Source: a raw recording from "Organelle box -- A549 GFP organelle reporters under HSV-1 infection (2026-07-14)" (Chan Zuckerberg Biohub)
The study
Live A549 human lung adenocarcinoma cells, each well carrying one GFP-tagged organelle marker, were left uninfected or infected with mCherry-tagged herpes simplex virus 1 (HSV-1) at MOI 3, and imaged every 3 h on a spinning-disk confocal. The collection lets organelles, cell form and nuclei be compared with and without virus.

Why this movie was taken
It is one field of the uninfected control, well B1, one of 16 control fields for this marker; 32 infected fields share its layout and fixed contrast. Top left: GFP-tagged NCLN, an endoplasmic reticulum marker (maximum projection, which may not span the cells' whole depth). Top right: label-free phase, one plane. Bottom left: the virus's mCherry channel, one plane; no virus was added here. Bottom right: Hoechst (DNA), one plane. Seven frames at 0, 3, 6, 9, 12, 15 and 18 h after virus was added to the infected wells; 0.351 µm per pixel. Fluorescence is shown with gamma 0.7 and the brightest parts can saturate. Bleaching, drift and focus are not corrected. Cells can move, divide or detach unseen between frames. The field was not chosen for what it shows.

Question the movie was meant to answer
Without virus, what happens, if anything, to the NCLN signal, cell shape and number, and nuclei over 18 h, as a baseline for the infected wells?

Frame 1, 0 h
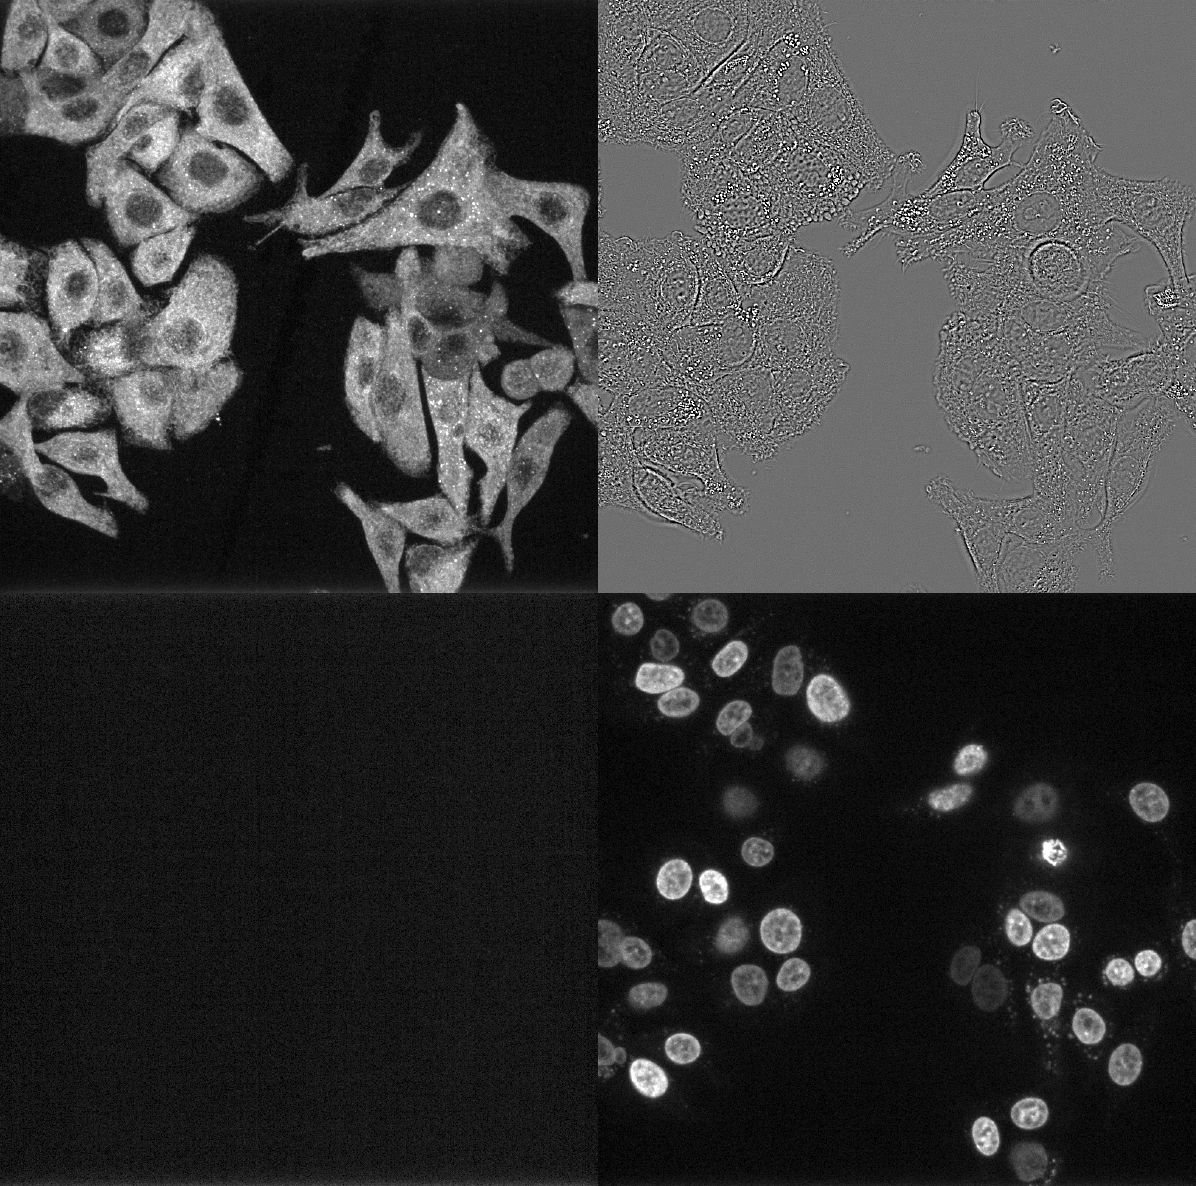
These A549 cells, epithelial-like cells from a human lung adenocarcinoma, are growing as healthy, uninfected islands with open ground still to fill. Nicalin (NCLN) is an ER membrane protein; other work places it with TMEM147 and NOMO in a complex at the translocon that helps insert multi-spanning membrane proteins. Its GFP tag therefore maps the ER, which here fills each cytoplasm, leaves the nucleus as a darker oval and thins toward the cell edges. Signal strength differs between neighbours, probably through both expression and cell thickness. Some cells also carry bright puncta, which could be ER-derived clusters, lysosomes holding tagged protein or autofluorescence.

The cells range from broad and tightly apposed within islands to spindle-shaped with long processes at the margins, as expected for adherent, motile cells. Most nuclei are smooth interphase ovals with textured chromatin. The population is cycling: one rounded cell in the right-hand island holds compact, condensed chromosomes, most likely in mitosis, and nearby a pair of small nuclei in two rounded, touching cells are probably recent daughters.

The mCherry channel is empty, as it should be without virus. The experiment now asks how much ER signal, shape, number and nuclei change through growth and imaging alone.

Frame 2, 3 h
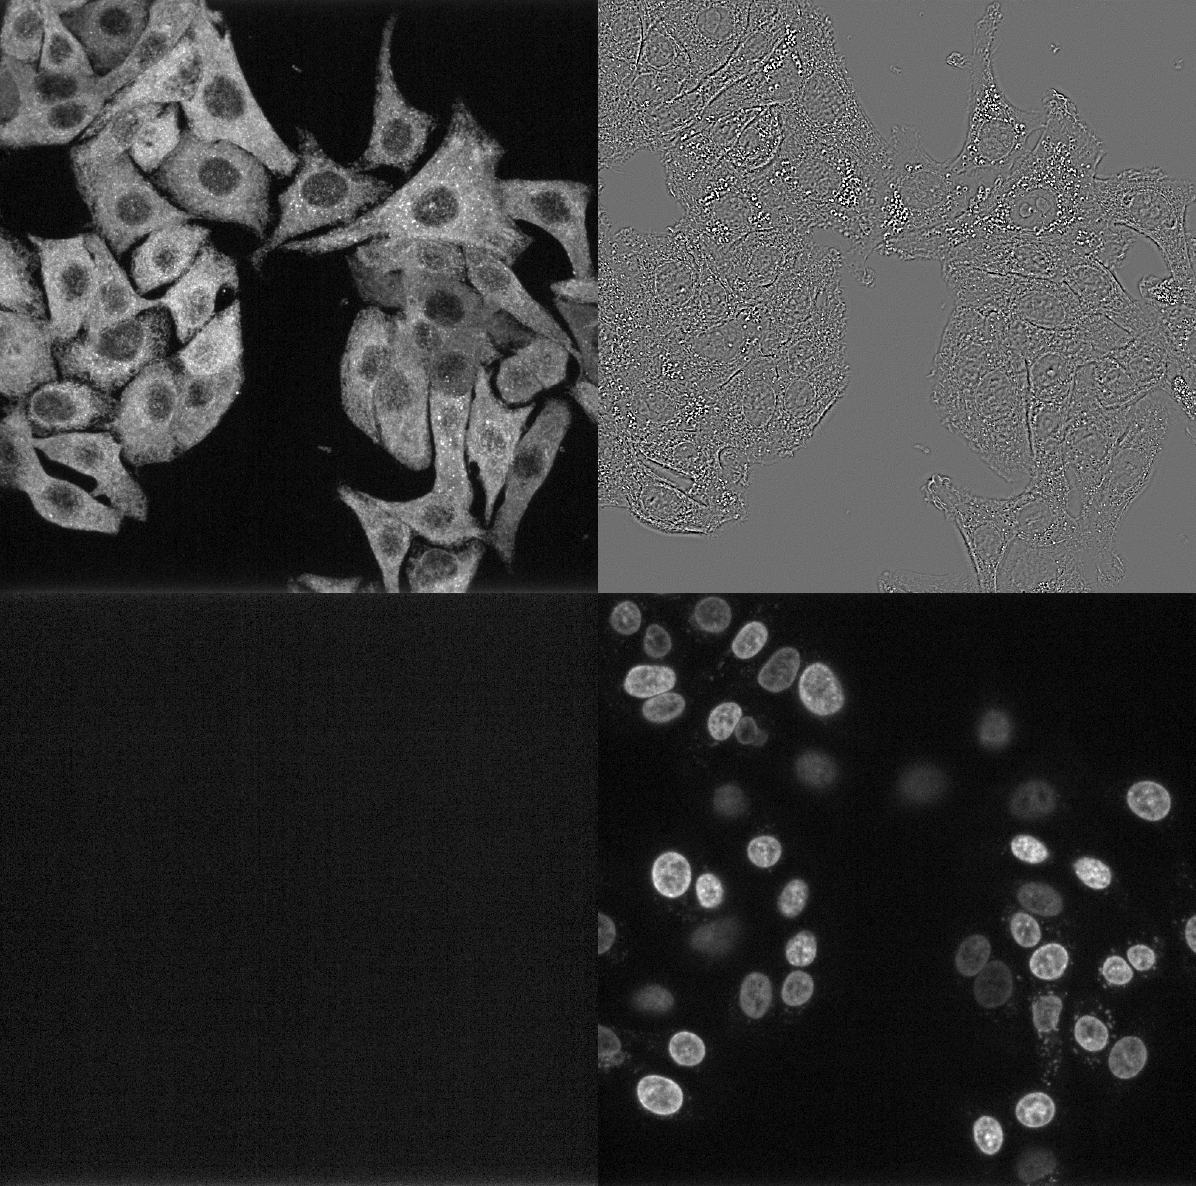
The uninfected population is dividing and spreading. The condensed cell in the right-hand island has left mitosis: two smooth, similar-sized interphase nuclei now lie near its former position, in flattened, NCLN-positive cells, supporting the earlier mitotic call. In the left island, two smaller nuclei in two cells replace the single large nucleus of a broad marginal cell, so it most likely entered and finished mitosis unseen between frames. Both daughters in each pair carry NCLN signal around a dark nucleus, as expected if the ER is shared out and respreads after division.

Cells at the gap are also migrating. The two overlapping spindle cells have separated: one extends a long process into open ground, while the other has flattened between the islands, nearly closing the gap there. Its nucleus looks broader, probably from spreading, but its dimmer Hoechst may reflect focus.

Elsewhere NCLN stays reticular and cytoplasmic, puncta persist, and mCherry remains empty.

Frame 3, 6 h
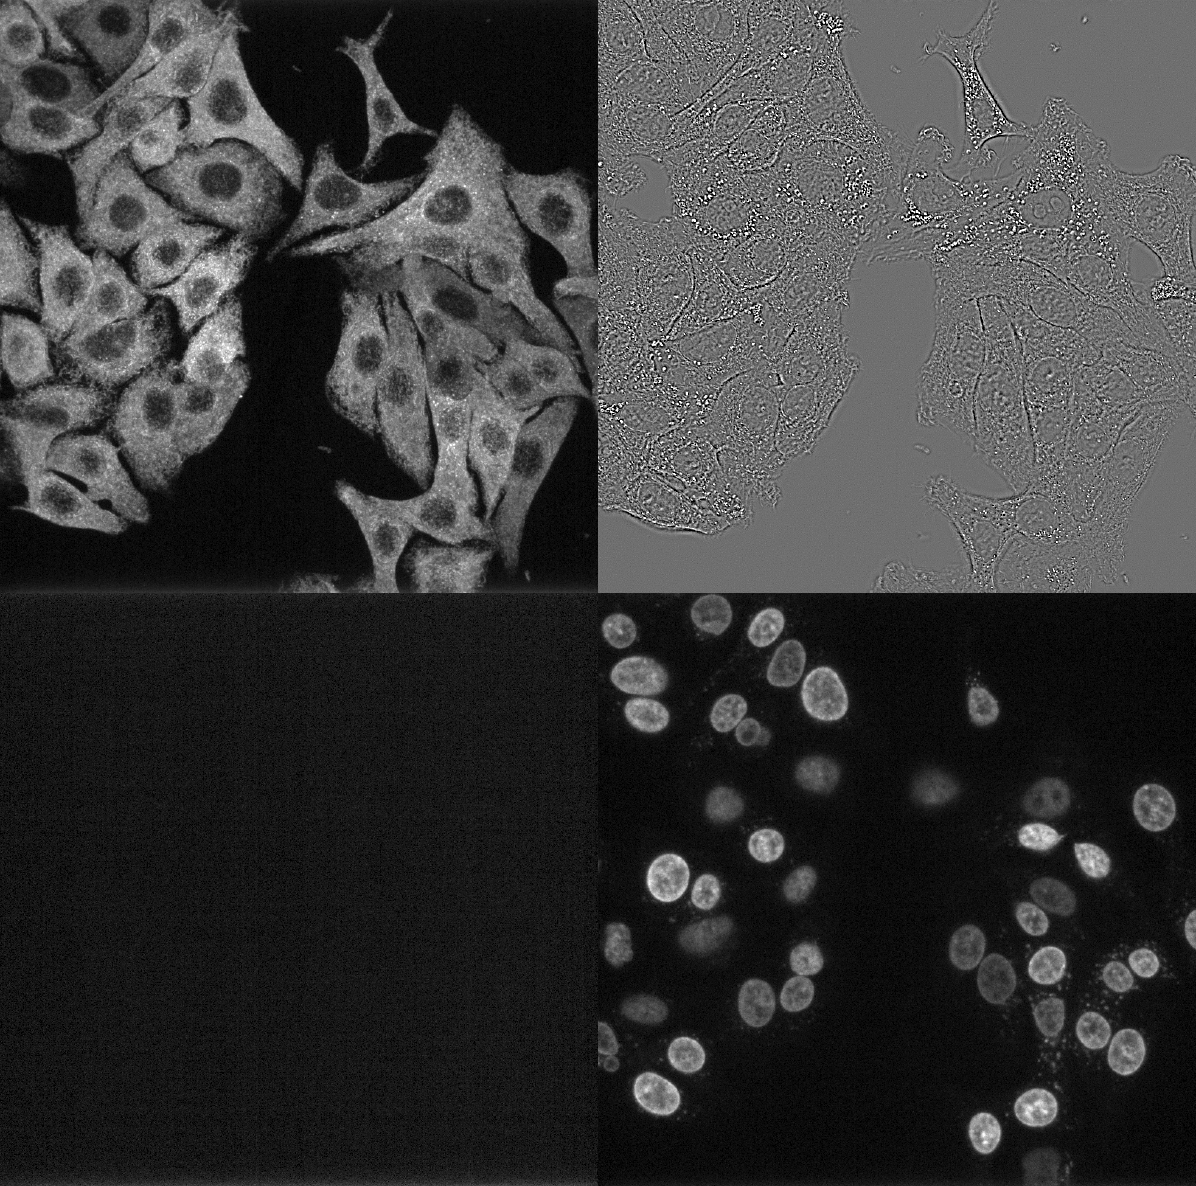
No cell clearly divides in this interval; the control cells mainly migrate and spread, and in phase they now cover about 74% of the field, against 66% at 0 h. Thin lamellae already join the two islands across the upper gap. The spindle cell at the gap has polarised: its front branches into open ground, its nucleus has moved forward and narrowed, and a thin tail still reaches back toward its neighbours, as expected when actomyosin pulls the body forward before the rear releases. In the right-hand island, the rounded pair called recent daughters has flattened, with NCLN spread around both nuclei, which supports that call.

Two bright, similar nuclei higher in that island, probably daughters of the earlier mitosis, have drawn from about 24 to 21 µm apart, centre to centre, and now point at each other. A residual chromatin bridge could tether them, but no strand is visible, so cytoskeletal strain is also possible.

NCLN remains cytoplasmic, but its mean signal over cell area is about 18% below 0 h while the field's summed signal is only 9% lower. Spreading probably thins the ER seen in projection; bleaching or focus could add. Bright puncta dim in step. Extranuclear Hoechst specks are clearer in some right-island cells, perhaps dye in lysosomes. mCherry stays empty.

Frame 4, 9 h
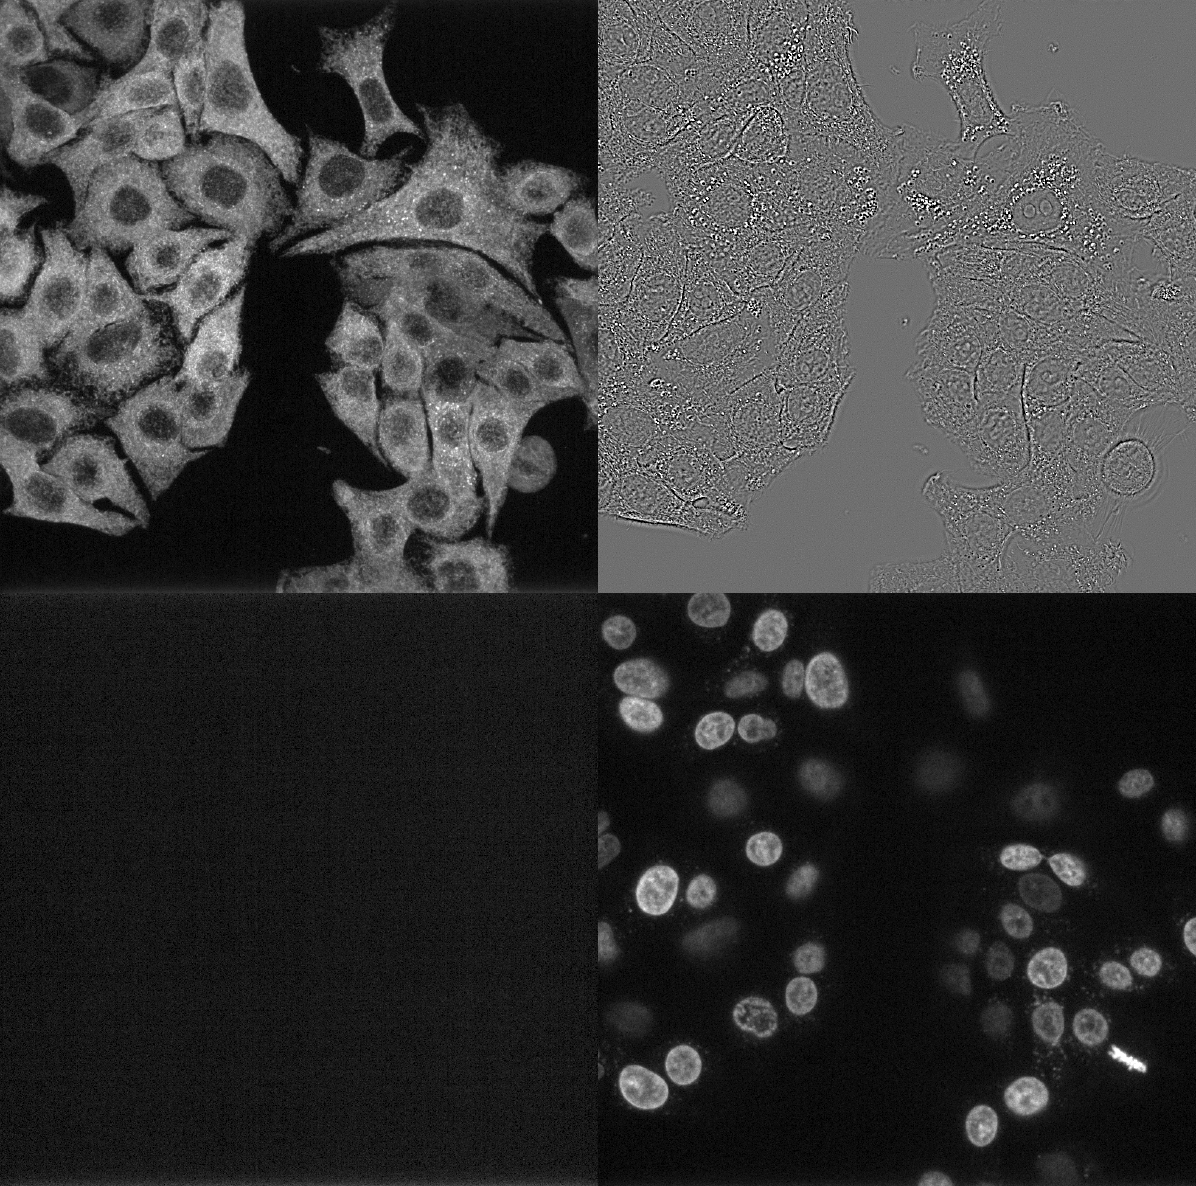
Division resumes in the uninfected population, with cells at several stages. The elongated cell at the lower edge of the right-hand island has rounded up, leaving retraction fibres on the substrate, and its chromosomes form a compact bar: a metaphase plate seen edge-on. NCLN still fills its cytoplasm, as expected because the mitotic spindle sits in a zone free of ER while membranes pack around it (PMC10336565). In the left island, one nucleus now has coarse, separated chromatin clumps in a still-flat cell, probably prophase.

Two elongated cells at the gap-facing edge of the right island have been replaced by four compact, NCLN-positive cells, so both most likely divided unseen. Smaller paired nuclei suggest two more divisions, one at that island's far side and one high in the left island.

The pointed nuclei have drawn together to about 17 µm between centres, and their tips now meet in a narrow Hoechst-positive neck. This strengthens the case for a chromatin bridge, though two touching nuclear tips blurred together could look the same. The spindle cell has shortened its tail and broadened its front. Bright puncta stand out in some cells but are not more numerous across the field than at 6 h, so they do not rule out bleaching as one cause of the earlier dimming. mCherry stays empty.

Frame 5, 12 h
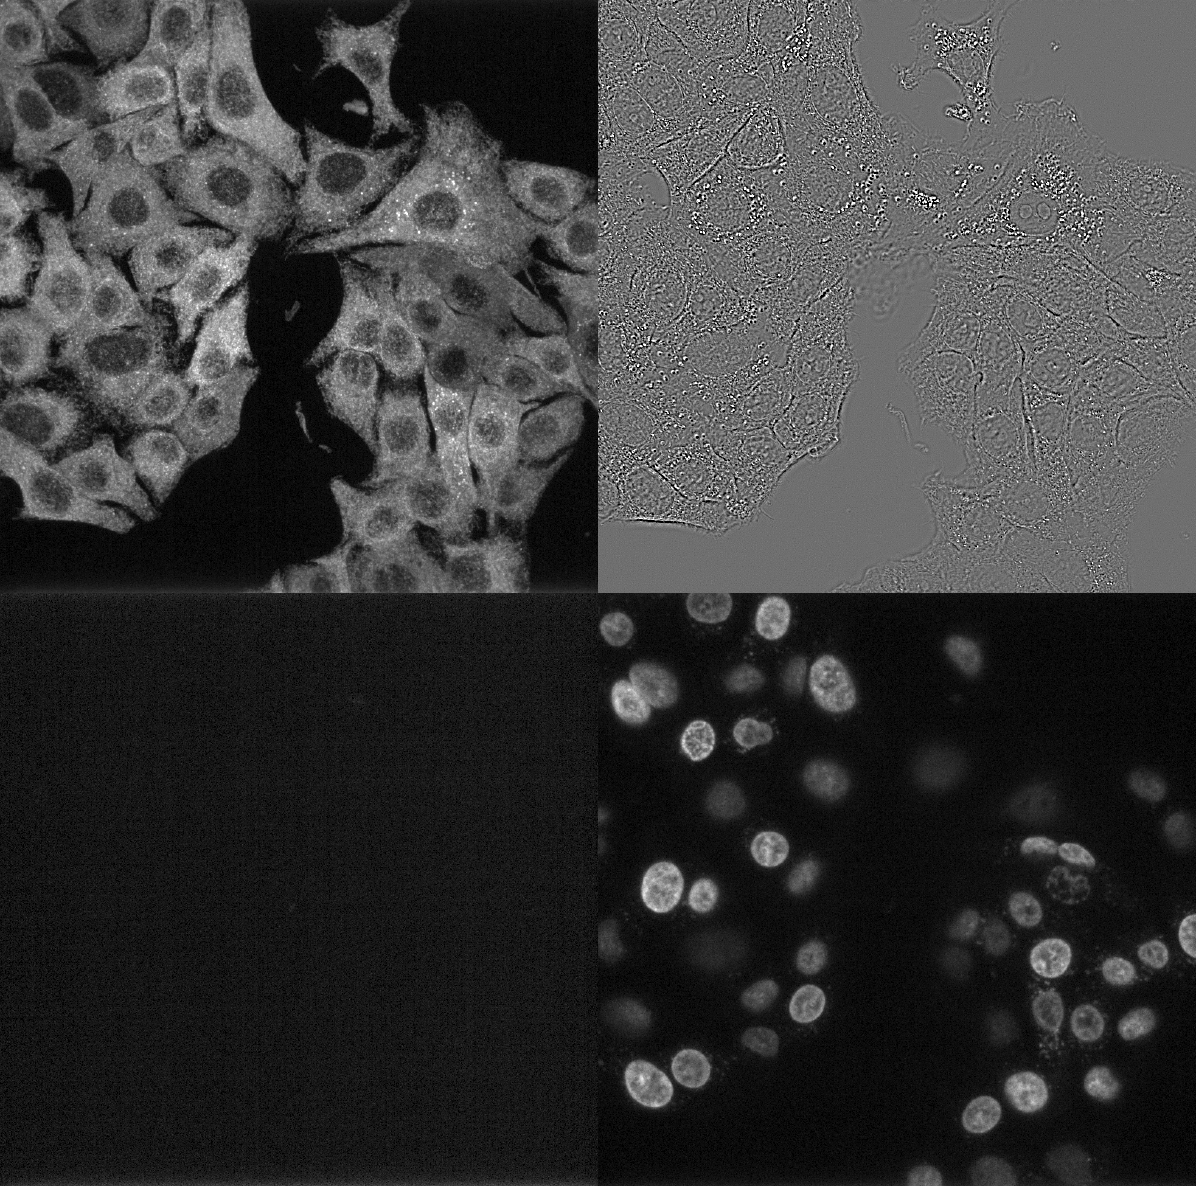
The control cells complete the divisions begun earlier, and more enter mitosis. The metaphase cell has been replaced by two flattened cells with separate, smooth nuclei. The left-island nucleus called prophase has likewise given way to two smaller nuclei, supporting that call. NCLN surrounds the nucleus in all four daughters, so each inherited ER.

High in the left island, beside a cell with a two-lobed nucleus, a bright nucleus now shows coarse, condensed chromatin in a flat cell, probably early prophase. In the right island, a nucleus just below the pointed pair also holds coarse clumps. Early prophase is likely there too, though its dimness leaves abnormal condensation possible. The pointed nuclei now touch end to end, with centres about 14 µm apart; no free strand is visible, so a chromatin bridge is still unproven.

The spindle cell has lost one of its two rear extensions, and an NCLN-positive fragment now lies beside it, possibly shed cytoplasm. Very faint mCherry marks coincide with this fragment and debris in the gap, so autofluorescence is likelier than virus. NCLN stays cytoplasmic; its mean over cell area is about 22% below 0 h, but the field's summed signal is only 4% lower, so ER is spread thinner rather than clearly lost. Puncta gather near the nucleus of the large cell bordering the gap.

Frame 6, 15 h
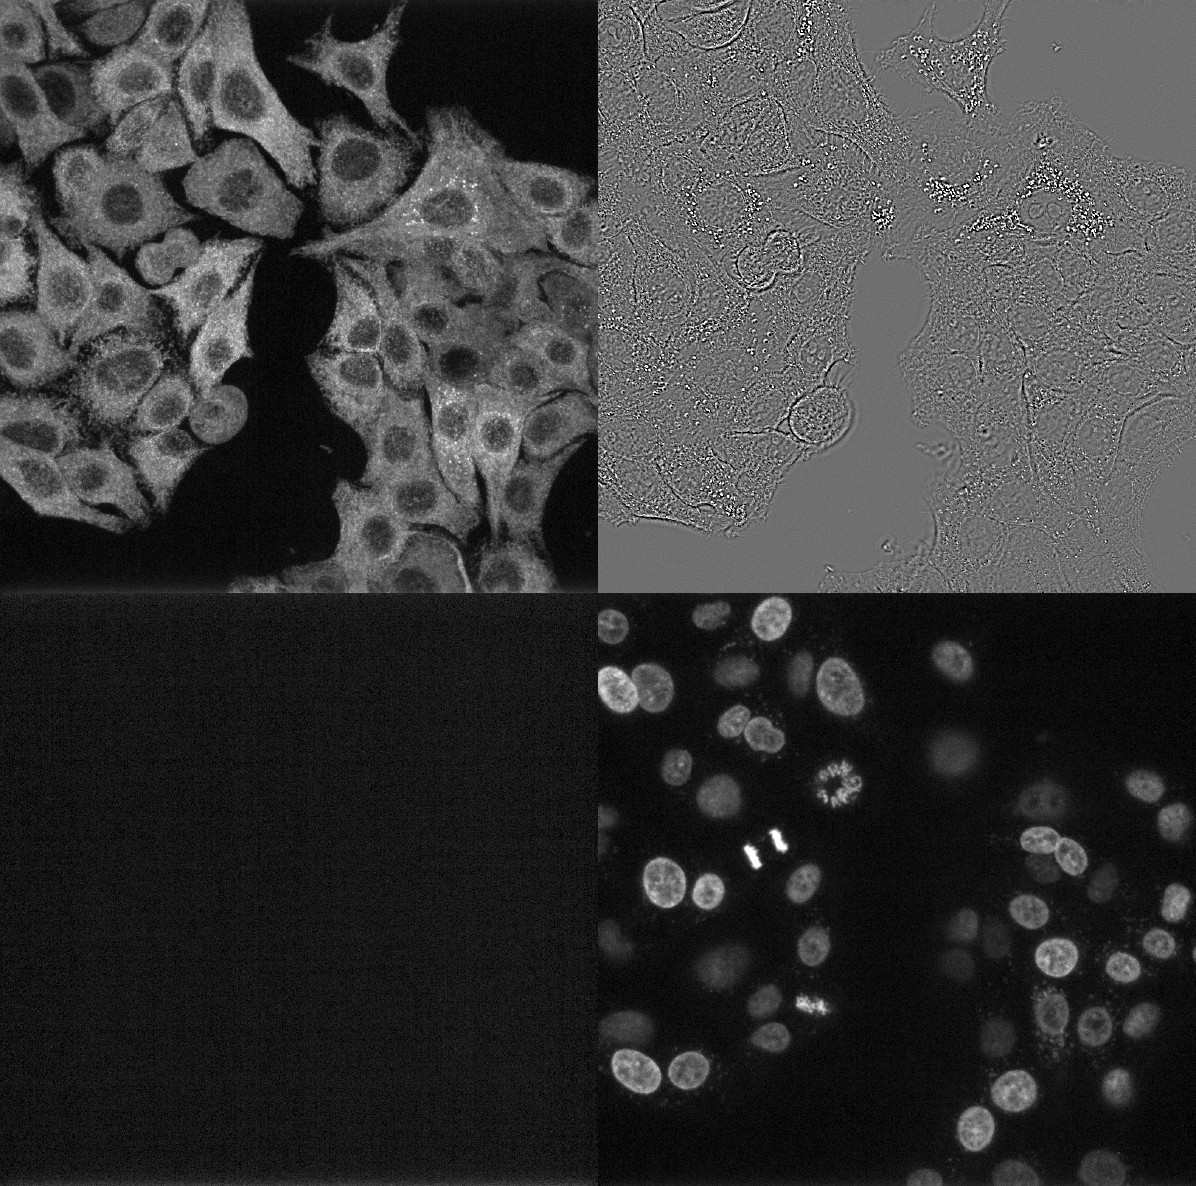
The uninfected left island enters a burst of division, with three cells caught at successive stages. Furthest along is a cell with two compact, parallel chromosome sets and a deep cleavage furrow: late anaphase, with the actomyosin ring dividing the cytoplasm and NCLN present in both halves. A faint Hoechst strand lies between the sets, possibly lagging chromatin or a fine bridge. At the gap, a marginal cell has rounded up, its ragged bar of chromosomes suggesting late prometaphase or metaphase. Above them, a still-flat cell arranges condensed chromosomes in a ring, probably prometaphase. NCLN has withdrawn from its borders, but phase texture persists there, so these dark gaps are probably thin, ER-poor margins, not bare ground.

Both nuclei with coarse chromatin at 12 h have been replaced by pairs: two separate nuclei high in the left island and two dim ones in the right, favouring prophase over abnormal condensation. A cell at the upper border of the left island has also become compact, with a smaller nucleus, and has probably just divided. The pointed pair has rounded into touching ovals about 12 µm apart at their centres, so any tension between them has probably eased; this does not exclude an earlier chromatin bridge.

The spindle cell's neighbouring fragment has gone, along with the faint mCherry marks. NCLN puncta persist around the large gap cell's nucleus.

